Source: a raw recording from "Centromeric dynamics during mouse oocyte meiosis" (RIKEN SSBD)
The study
A collection of confocal time-lapses of mouse oocytes in meiosis, on SUMO, PIAS ligases, Sgo2 and PP2A at centromeres, and on centromeric cohesion.

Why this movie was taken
It is one of several recordings of oocytes with dominant-negative PIAS tethered to kinetochores through CENP-C and a Rec8 fragment. Here the fragment is, by its name (nc), non-cleavable; sister movies use one that is, by its name, cleavable. Left: fluorescence, a maximum projection of 10 planes 2.6 µm apart; green is mNeonGreen on the fusion, magenta is H2B-mCherry (chromosomes). Right: transmitted light, middle plane only. 0.119 µm per pixel, field 30 µm. 161 frames, about 5.86 min apart, 0 to 937.1 min; stage at the first frame not recorded. Two frames are missing and black. Whole-field jumps are probably the microscope re-centring on the chromosomes. Images are smoothed, gamma 0.8, with fixed contrast per channel, so a weak channel may show mostly background; bleaching is uncorrected. Projection hides depth, and the small field may not hold the whole oocyte.
Question the movie was meant to answer (inferred from the record): in an oocyte carrying the non-cleavable fusion, where and when is the green signal seen, and how do the chromosomes behave over time?

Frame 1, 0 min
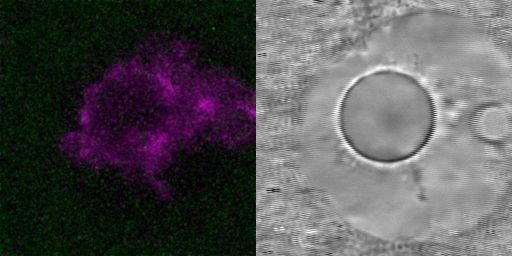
This is a mouse oocyte still at the germinal-vesicle stage of prophase I, with its nucleus intact. The nucleus fills most of the field and has a smooth boundary against the granular cytoplasm. In transmitted light it holds a nucleolus about 11 µm wide and a smaller one beside it. H2B-mCherry shows decondensed chromatin wrapped around the large nucleolus, with strands reaching toward the small one and brighter patches that are probably heterochromatin. No individual bivalents can be made out yet.

In normal meiosis I, the nuclear envelope breaks down, chromosomes condense and a spindle aligns the bivalents. Rec8 cohesin along the arms holds homologues together until separase cleaves it at anaphase I. Sgo2 and PP2A protect centromeric Rec8, so sister chromatids stay paired until meiosis II. PIAS ligases attach SUMO to target proteins. Here CENP-C should carry dominant-negative PIAS to kinetochores, and the Rec8 linker, by its name, should resist separase and so keep it there through anaphase. The test is whether chromosomes still align and separate properly.

The mNeonGreen fusion shows no convincing centromeric foci, only background and an isolated speck. It may be scarce, not yet expressed or too dim at this contrast, so its absence is not established.

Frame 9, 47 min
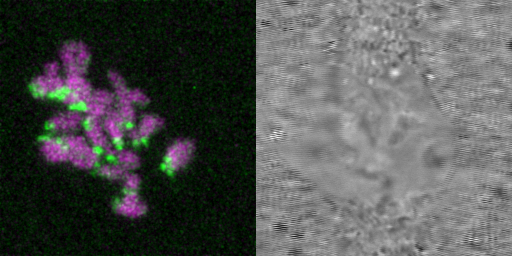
The oocyte has resumed meiosis, losing its germinal vesicle and resolving its chromatin into bivalents. The large nucleolus pales by 18 min and has collapsed into granular remnants by 23 min. The nuclear border is still largely smooth then but broken up by 29 min, placing envelope breakdown around 23–29 min, although arcs of the border can still be traced at 47 min. Cdk1 activation, known to drive these steps, is the likely cause. The chromatin gathers, then compacts into separate bodies, including a ring-shaped bivalent at 41 min. By 47 min they remain scattered in a granule-poor zone left by the nucleus, without a metaphase plate.

The fusion first appears as faint foci at 29 min and brightens sharply by 47 min, mostly at chromosome ends, where mouse telocentric centromeres lie. This fits CENP-C targeting. Probably breakdown admits a dilute cytoplasmic pool, though cell-cycle-dependent binding or new synthesis could contribute.

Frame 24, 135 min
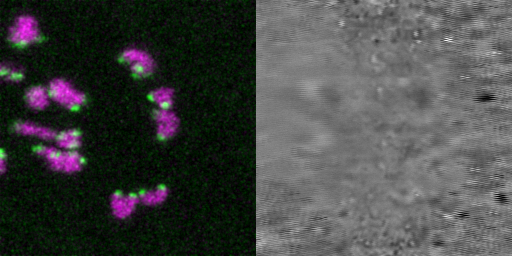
The oocyte is in prometaphase I, and its bivalents have dispersed from one loose mass into individual bodies. The mass opens by 59 min, and by 76 min many bivalents stand apart. By 135 min those in view lie around a largely chromosome-free centre, with more cut off by the field edge. In other mouse oocytes, microtubules assembling after envelope breakdown push chromosomes outward onto a growing ball, then into a belt. That is probably happening here, though microtubules are unlabelled.

The fusion stays in compact foci without obvious arm signal. Its early patches resolve into separate foci as clustered centromeres disperse. Several bivalents carry foci at opposite ends and some look drawn out, suggesting tension between homologues. Others, especially lower ones at 135 min, turn their foci toward the empty centre, as if kinetochores face the microtubules. No plate or homologue separation is visible.

An arc of the old nuclear border still outlines the granule-poor zone at 59 min and is no longer clear by 94 min, so remnants of the border outlast envelope breakdown.

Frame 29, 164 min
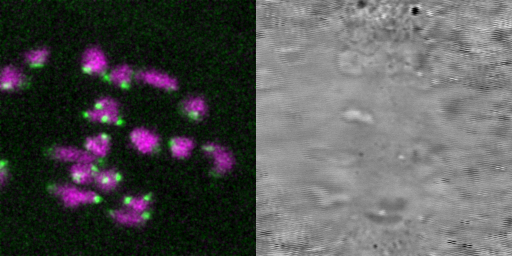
The oocyte remains in prometaphase I, with its bivalents rearranging as separate bodies and no plate formed. Many still sit in an arc, and between 146 and 152 min several there turn their fusion foci inward, as expected if kinetochores face a central microtubule mass. Others now lie inside the arc, probably on the near or far side of a ball of microtubules. New bivalents appear by 146 min well away from the field edge, so they probably entered the imaged depth; the empty centre noted at 135 min may therefore have partly reflected limited depth.

A long bivalent in the lower cluster keeps a focus at each end from 146 to 164 min, consistent with homologous kinetochores being pulled apart while chiasmata and arm cohesion still hold them. By contrast, the bivalent nearest the bottom changes shape and focus arrangement repeatedly, suggesting rotation or unstable attachment. The fusion stays confined to compact foci. One body near the centre shows four at 164 min, perhaps resolved sister kinetochores, though overlapping bivalents could look the same. No homologue separation is evident.

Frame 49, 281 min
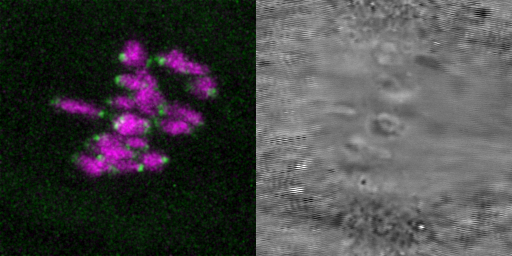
The oocyte has moved into late prometaphase I: its bivalents are bi-orienting and drawing together into a rough band, but not yet a tight plate. The scattered bivalents have already come closer by 205 min. By 223–240 min many are drawn out along one shared axis, with fusion foci at opposite ends. This is the pattern expected when homologous kinetochores attach to opposite poles and are pulled apart while chiasmata and arm cohesion resist. The dominant-negative fusion therefore has not prevented bi-orientation, at least for these bivalents.

Between 240 and 281 min the group narrows along that axis and stacks across it. A smooth, granule-poor zone extends to both sides, probably an elongated spindle, which would mean the microtubule ball has become bipolar. Congression is incomplete: at 281 min a stretched bivalent lies well to one side, with others displaced opposite.

The fusion remains at chromosome ends. Its foci look dimmer by 281 min, but bleaching could explain this. No homologue separation is visible.

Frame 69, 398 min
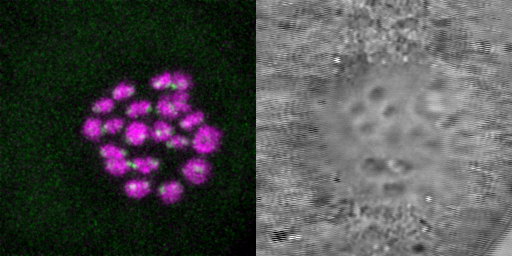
The oocyte still holds its bivalents together in late prometaphase or metaphase I, while its spindle appears to swing from lying in the image plane toward pointing at the viewer. From 299 to 357 min, drawn-out bivalents keep fusion foci at opposite ends along a shared axis that tilts from frame to frame. They form a loose band with stragglers on both sides, so bi-orientation persists but alignment stays incomplete.

By 381 min the bivalents look shorter and spread apart, and by 398 min they form a disc of compact bodies with foci lying over them. The granule-poor zone becomes rounded too, as expected for a spindle seen nearly end-on. Loss of tension could also shorten bivalents, but would not readily explain that change. Cytoplasmic forces probably turn the spindle.

Roughly 20 bodies can be counted, matching the mouse's 20 bivalents and arguing against homologue separation. Alignment along the spindle axis is now hidden by the projection, and the weaker-looking foci need not mean fusion loss.

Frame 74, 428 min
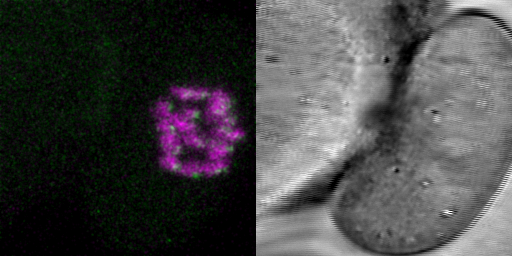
The oocyte has entered anaphase I and is cutting off its first polar body, so the non-cleavable fusion has not blocked homologue separation. At 404 min roughly 20 paired bodies remain; by 410 min about 30 smaller ones are resolved, as expected if two separating sets overlap in a nearly end-on view. By 416 min roughly 20 lie in one ring-like group, with a few dim bodies trailing toward the oocyte interior. These are probably part of the other set near the limit of the imaged depth, although laggards are possible. The speed and synchrony suggest APC/C activation and separase cleavage of endogenous arm Rec8.

A small lobe bulges at the cortex by 416 min, the furrow is deep by 422 min, and by 428 min a cleft outlines the polar body, which contains the visible chromosomes as they crowd together. Its cytoplasm is smoother than the granular oocyte beside it. The set left in the oocyte is out of view.

Fusion foci persist on the separated chromosomes, but their contrast falls by roughly a third between 404 and 416 min. Homologous centromeres no longer overlapping, greater depth or cutting of some fusion could each explain this. The count fits paired sister chromatids, but overlap prevents proof.

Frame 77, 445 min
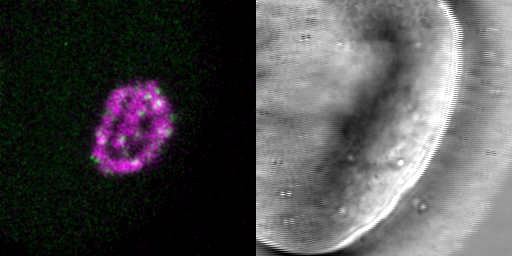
The oocyte has moved into late anaphase or telophase I, with one separated chromosome set now packed into a compact, perforated ring or disc. From 428 to 445 min its outline becomes rounder and single chromosomes become harder to tell apart. Mouse oocytes normally clump their chromosomes between the divisions without forming a full nucleus, and nothing here resembles nuclear re-formation. The gaps would fit chromosomes gathered around a spindle pole seen nearly end-on.

The fusion persists as discrete foci around and within this set, so it stays at centromeres after homologue separation. A linker that resists separase would allow this, but a sister oocyte with the cleavable fusion also shows clear foci soon after anaphase, so persistence alone does not show that the linker is uncut.

The cleft is still sharp at 433 min, then leaves view as a broad cell outline fills the field, probably because the polar body turns or the focal plane shifts. At 439 min that outline curves in on both sides, about 26 µm apart, around smooth cytoplasm. Whole oocytes are known to be about 70 µm across, so this is almost certainly the first polar body, seen at its broadest.

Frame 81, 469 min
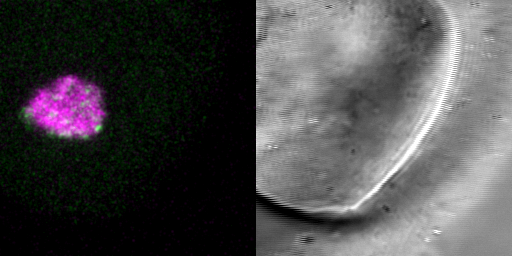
The separated chromosome set keeps tightening in telophase I or the transition to meiosis II. The gaps in the perforated ring narrow by 451–457 min and are essentially closed by 469 min, leaving a dense, blunt-cornered clump without a visible nuclear outline. Its projected area falls from about 84 to 59 µm² as H2B-mCherry brightens. Chromosome clumping probably accounts for much of this, but the set may also be tilting, which would shrink its projected area and hide the gaps.

The chromosomes also travel roughly 8 µm away from the nearby cortex, most quickly after 463 min. The cell border stays nearly in place, so re-centring alone cannot explain this. Residual spindle forces, cytoplasmic flow or rotation of the compartment could.

The fusion remains in foci across the set, several now at its rim, extending the evidence that it stays after homologue separation. Sister separation cannot be judged in the clump.

The compartment keeps its smooth cytoplasm, and its fusion background stays at about half that of the oocyte before division. A thin, small cell would give this in a projection through depth, which supports the polar-body identity even though no cleft is in view.

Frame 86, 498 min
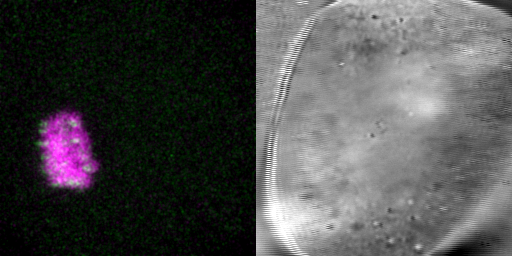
The separated chromosome set is holding together as one compact mass as meiosis I gives way to a meiosis II-like state, and it now looks like a plate seen nearly from the side. The clump stays broad until 486 min, when it is almost round and about 9 µm across. It then narrows quickly to a block about 5–6 µm thick and 9 µm long by 498 min. A disc turning edge-on best explains such a fast change, through rotation of a forming spindle or of the whole compartment, whose borders also shift. Chromosomes aligning on a meiosis II spindle could contribute, but without labelled microtubules this is not established.

The fusion remains in foci along both faces and across the block, some 90 min after homologue separation began. No second chromosome group or sister separation is visible.

Both sides of the compartment can now be traced, roughly 28 µm apart. That is far too narrow for the oocyte, so the tracked set lies in a broad first polar body.

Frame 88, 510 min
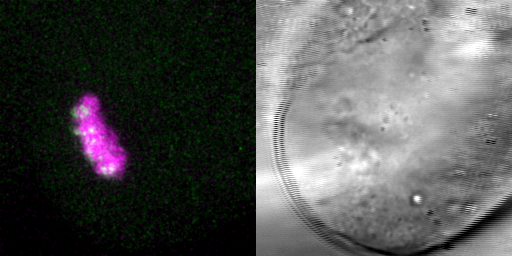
The visible chromosome set, still between meiosis I and II, now lies almost edge-on as a slim bar. It thins from about 6 µm to 4–5 µm, mostly by 504 min, while its length stays near 10 µm. This strengthens the reading of a turning disc, although further packing may add to it. The set also moves about 2–3 µm deeper into the cytoplasm relative to the nearest cortex, so residual spindle forces, cytoplasmic flow or turning of the whole cell are probably still acting.

The fusion persists in foci, about 100 min after homologue separation began. By 510 min most lie toward the cortex-facing side and the ends, with few on the inner face. That would suit kinetochores still facing one pole after anaphase I better than a bi-oriented metaphase II plate, but foci were more mixed at 504 min and projection blurs depth. Sister separation remains unseen.

The compartment's rounded lower edge is now in view, so its narrow, closed outline continues to fit a polar body and not the oocyte.

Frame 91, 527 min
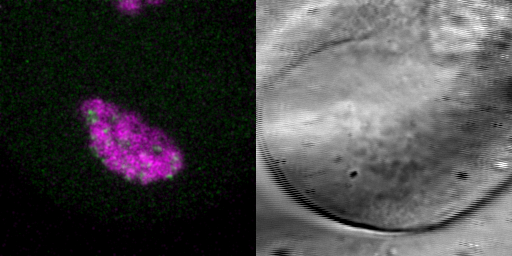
A second chromosome group has come into view, so homologue separation now has direct evidence on both sides. One dim body appears at 515 min, well inside the field, so it probably entered the imaged depth as the cells turned; several separate bodies follow at the field edge by 521 min. They lie about 15–16 µm from the tracked set, apparently beyond a curved border that sharpens by 527 min, on the side where the cytoplasm is granular. That favours completed cytokinesis over furrow regression, and makes these probably the chromosomes retained by the oocyte, while the tracked set sits in the polar body.

The tracked set opens from a bar about 10 by 4 µm to a paler, gapped oval about 13 by 6 µm, mostly after 515 min. A disc tilting back explains the width, but the added length suggests that the chromosomes are also loosening.

The fusion stays in small foci across this set, more along its cortex-facing edge, but none is clear on the other group, which is dim and cut by the field edge. Sister separation remains unresolved.

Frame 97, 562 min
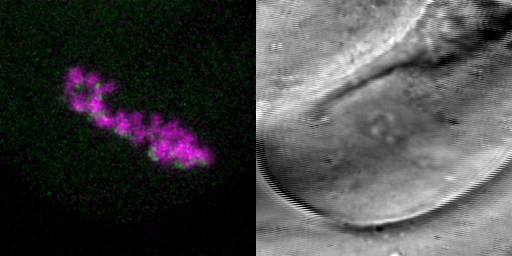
The oocyte's tracked chromosomes are coming out of their post-meiosis I clump, probably into prometaphase II. The oval first becomes notched and looser; by 545 min separate bodies can be told apart. It also lengthens from about 14 to 20 µm, mostly before 556 min, while its middle narrows to roughly 3 µm. Edge-on turning could explain the thinning, but not easily this much lengthening, so the chromosomes are really spreading. Microtubules of a re-forming spindle are a likely cause, perhaps arranging them in a belt seen edge-on. By 562 min one end curls into a small open loop and the other stays clumped, so this is not an orderly metaphase II plate.

The fusion remains, faintly, in small foci, many along the cortex-facing edge and some inside the loop. Paired, oppositely facing foci are not clear, so neither sister bi-orientation nor separation can be shown.

The boundary opposite the rounded cortex deepens into a cleft, further supporting completed cytokinesis. The second chromosome group is out of view.

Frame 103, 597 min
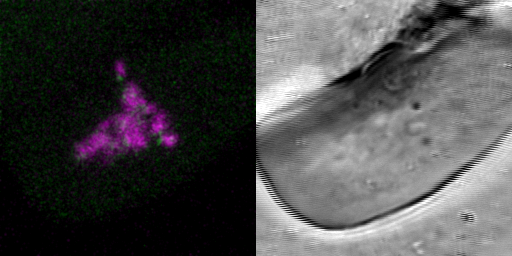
The tracked chromosomes are still rearranging, probably in a prometaphase II-like state, and have not reached a plate. Their belt shortens from about 18 µm at 568 min to 16 µm by 580 min, then between 580 and 592 min becomes a three-armed cluster roughly 11–12 µm across. So large a change in shape suggests real regrouping, perhaps microtubules pulling the belt inward, although a bent belt turning toward the viewer could contribute. The three arms could reflect a spindle with more than two poles, but that is a guess with microtubules unlabelled. By 597 min one small body stands apart beyond an arm's tip, so alignment remains disorderly.

The fusion stays in faint foci, some inside the cluster and others near the ends. Sister bi-orientation and separation remain unresolved.

The compartment now appears only about 15 µm thick, pressed against the larger, granular oocyte across the cleft, as expected for a broad, flattened first polar body seen from the side.

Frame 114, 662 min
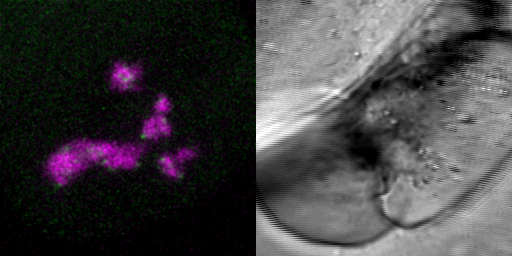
The tracked compartment is now dividing or fragmenting, with its chromosomes splitting unevenly into several groups rather than two ordered anaphase II sets. The three-armed cluster opens first: by 609 min a gap separates the largest group from the others, and the small outlying body moves farther off. A notch then cuts the free cortex by 621 min, and by 638 min a border crosses the compartment, with the largest group on one side and the smaller groups on the other. The border is less distinct again by 656–662 min. Actomyosin furrowing guided by spindle microtubules is a likely cause, though fragmentation is possible and complete closure is unproven.

A thin chromatin thread joins two smaller groups at 633–638 min, probably a stretched or entangled chromosome. By 662 min the outlying chromatin forms a small rosette with fusion signal near its centre, as if gathered around a pole. The multipolar-spindle guess gains support, but without proof.

The fusion persists faintly, and sister separation remains unresolved. Because the compartment is almost certainly the first polar body, this is not the oocyte attempting meiosis II.

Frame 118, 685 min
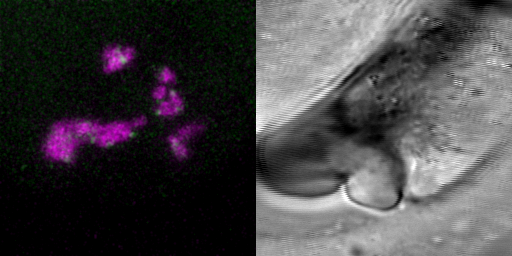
The tracked compartment keeps reshaping, and this now looks more like fragmentation than an orderly anaphase II. The border separating the largest chromosome group from the smaller ones is sharp again by 674 min. A rounded lobe about 6–7 µm wide then bulges beside it by 679 min and is well outlined at 685 min. It appears largely chromosome-free, so it is probably a cortical bleb or cytoplasmic fragment. Meanwhile the nearby cortex draws about 3 µm closer to the largest group, mostly after 674 min. Actomyosin contraction would explain both, although turning of the cell could contribute.

The largest group extends a tapering tail toward its neighbour, nearly touching it at 668–679 min, with a clearer gap by 685 min. A stretched or entangled chromosome is likely, but a break is not shown. The neighbouring group loosens into about three bodies, while the outlying rosette becomes oblong.

The fusion persists in small foci at group edges and within the former rosette. Sister separation remains unresolved.

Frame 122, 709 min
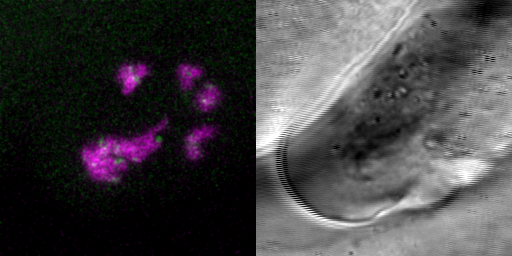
The tracked compartment now looks less like a completed division: the lobe that bulged at 685 min broadens by 691 min, flattens by 697 min and merges into a smooth rounded cortex by 703–709 min, and the notch beside it and the crossing border are lost. A contractile furrow or bleb relaxing as actomyosin tension falls would explain this. The chromosomes and cortex also shift together by several micrometres, so a turning cell or changed focal plane could hide a border that remains. The fragmentation favoured earlier is therefore less certain.

The chromatin stays unevenly divided. The largest group's tail reaches the smaller groups in projection at 697 min, then draws away as that group shortens from about 13 to 10 µm. A stretched chromosome or arm recoiling is probable, though a true link was never shown. Meanwhile the neighbouring group resolves into two separate bodies.

The fusion persists, with one compact focus beside the tail's base but none clear at its tip, so the tip may be chromosome arm. Sister separation remains unresolved.

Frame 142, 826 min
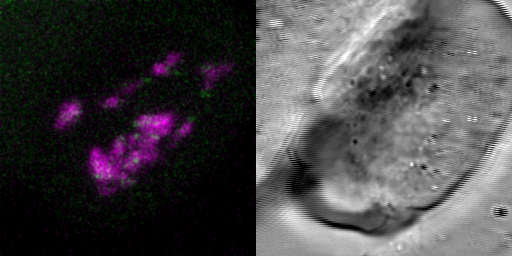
The tracked chromosomes keep dispersing without an ordered anaphase II. After the largest group's tail retracts by 726 min, a smaller group comes up against it and is indistinguishable from it by 750 min. The remaining small groups then split one after another: the former rosette lengthens by 767 min and is two bodies by 785 min, while another group stretches and parts by 808 min. These outlying bodies spread from about 12 to 20 µm as the largest group opens into a gapped mass. This asynchrony suggests disorganised spindle pulling rather than a synchronous loss of cohesion, with cytoplasmic flow an alternative.

The fusion persists, with several foci now in gaps beside the chromatin. These may be centromeres drawn away from arms, but sister separation remains unproven.

The cortex repeatedly folds and bulges, probably through actomyosin contraction, yet no border clearly crosses between the groups, so the 662 min division was probably incomplete or only apparent. The compartment's far border now reveals a width above 20 µm, so it presents a broader face. The neighbouring oocyte is granular, and where it fills the field its cytoplasmic fusion signal is about twice as bright, which keeps the polar-body identity.

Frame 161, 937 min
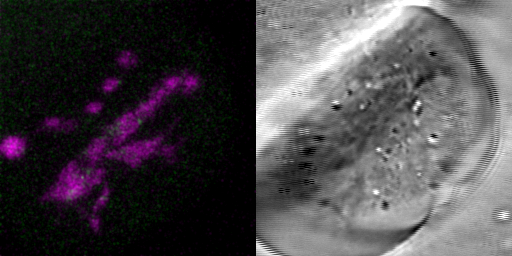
The tracked chromosomes end the movie scattered, without a metaphase II plate or ordered anaphase II. The main group stretches from about 15 to 22 µm. From 861 min its upper part draws into a slender bar, by 902 min a second arm stands out beside it, and by 937 min a short tail trails from the clumped end. Outlying bodies form a row alongside and become rounder. A thin chromatin thread, clearest at 902–920 min, is reduced to a short piece by 937 min, probably a stretched chromosome recoiling or breaking. Disorganised microtubules or cytoplasmic flow could pull the chromatin this way.

The fusion marks small foci throughout, some on sides facing the gap between bar and row, where microtubules might lie. Strong foci roughly halve in number between about 896 and 937 min, leaving them sparse and faint; bleaching could explain this. Sister separation remains unproven.

The cortex notches near 879 min and is smooth again by 920 min, fitting transient contraction or turning. The disorder cannot be blamed on the non-cleavable linker: the compartment is almost certainly the first polar body, and in a sister movie with the cleavable fusion the chromosomes in the polar body also scatter.

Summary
A mouse oocyte resumes meiosis, holds homologues together as bivalents until they bi-orient, then separates them at anaphase I while centromeric cohesion normally keeps sisters paired. Here the germinal vesicle breaks down from about 23–29 min, and separate bivalents carry fusion foci by 47 min. They spread outward by 135 min, probably on a microtubule ball, and bi-orient by 223–281 min in a loose band. The spindle probably turns end-on by 398 min, when about 20 bodies are visible. Homologues separate at about 404–416 min, a polar body is cut off by 422–428 min, and a second chromosome group appears at 515–527 min.

From then on the recording follows the set in the first polar body, almost certainly: the compartment is only about 15–28 µm across where both sides show, with smooth cytoplasm, beside a granular cell whose cytoplasmic fusion signal is later about twice as bright. This set clumps and turns edge-on by 498–510 min, loosens from 515–527 min, and from 545 min disperses, dividing unevenly by 662 min. The cortex folds and relaxes repeatedly without a proven second division. At 937 min the chromosomes lie scattered. The oocyte's own meiosis II is not recorded, beyond a glimpse of its chromosomes.

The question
The movie answers it for meiosis I. The fusion is not detected at 0 min, appears faintly at 29 min and marks chromosome ends, as expected for centromeres, by 47 min. It stays in foci through bi-orientation (223–398 min), loses roughly a third of its contrast as homologues separate (404–416 min), and remains on the separated set to the end, with foci sparse and faint by 937 min, when bleaching could contribute. Homologues bi-orient and separate (404–428 min, supported by 515–527 min), so the fusion does not block anaphase I. Persistence does not prove an uncut linker, because sister oocytes with the cleavable fusion also show foci after separation. The late scattering (545–937 min) says little about the fusion, because it happens in a polar body and also occurs in the polar body of a cleavable-fusion oocyte. Sister separation and linker cleavage remain unresolved.

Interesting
1. Fusion foci brighten sharply around envelope breakdown (29–47 min). A cytoplasmic pool may reach centromeres only then, or binding may depend on cell-cycle kinases. The timing is fairly sure, the cause is not. Photobleaching recovery, and holding oocytes in prophase with a Cdk1 inhibitor, could test this.

2. The polar body's chromosomes break into groups asynchronously, with threads (633–638, 902–920 min) and a rosette centred on fusion signal (662 min). Disorganised or multipolar microtubules could do this, in a small cell lacking the oocyte's capacity to hold a metaphase II spindle. That cause is a guess. Labelled tubulin in larger fields following both daughters, with controls without PIAS, would help; chromosome spreads of the oocyte would show whether sisters are paired.

3. The polar body's cortex notches and bulges repeatedly (621–709, 879–920 min), then smooths. Actomyosin furrows may start without completing, perhaps because the microtubule signal is disordered. Shape change is likely, but turning could mimic regression. Labelled myosin and membrane in full volumes, with myosin inhibition, could distinguish these.

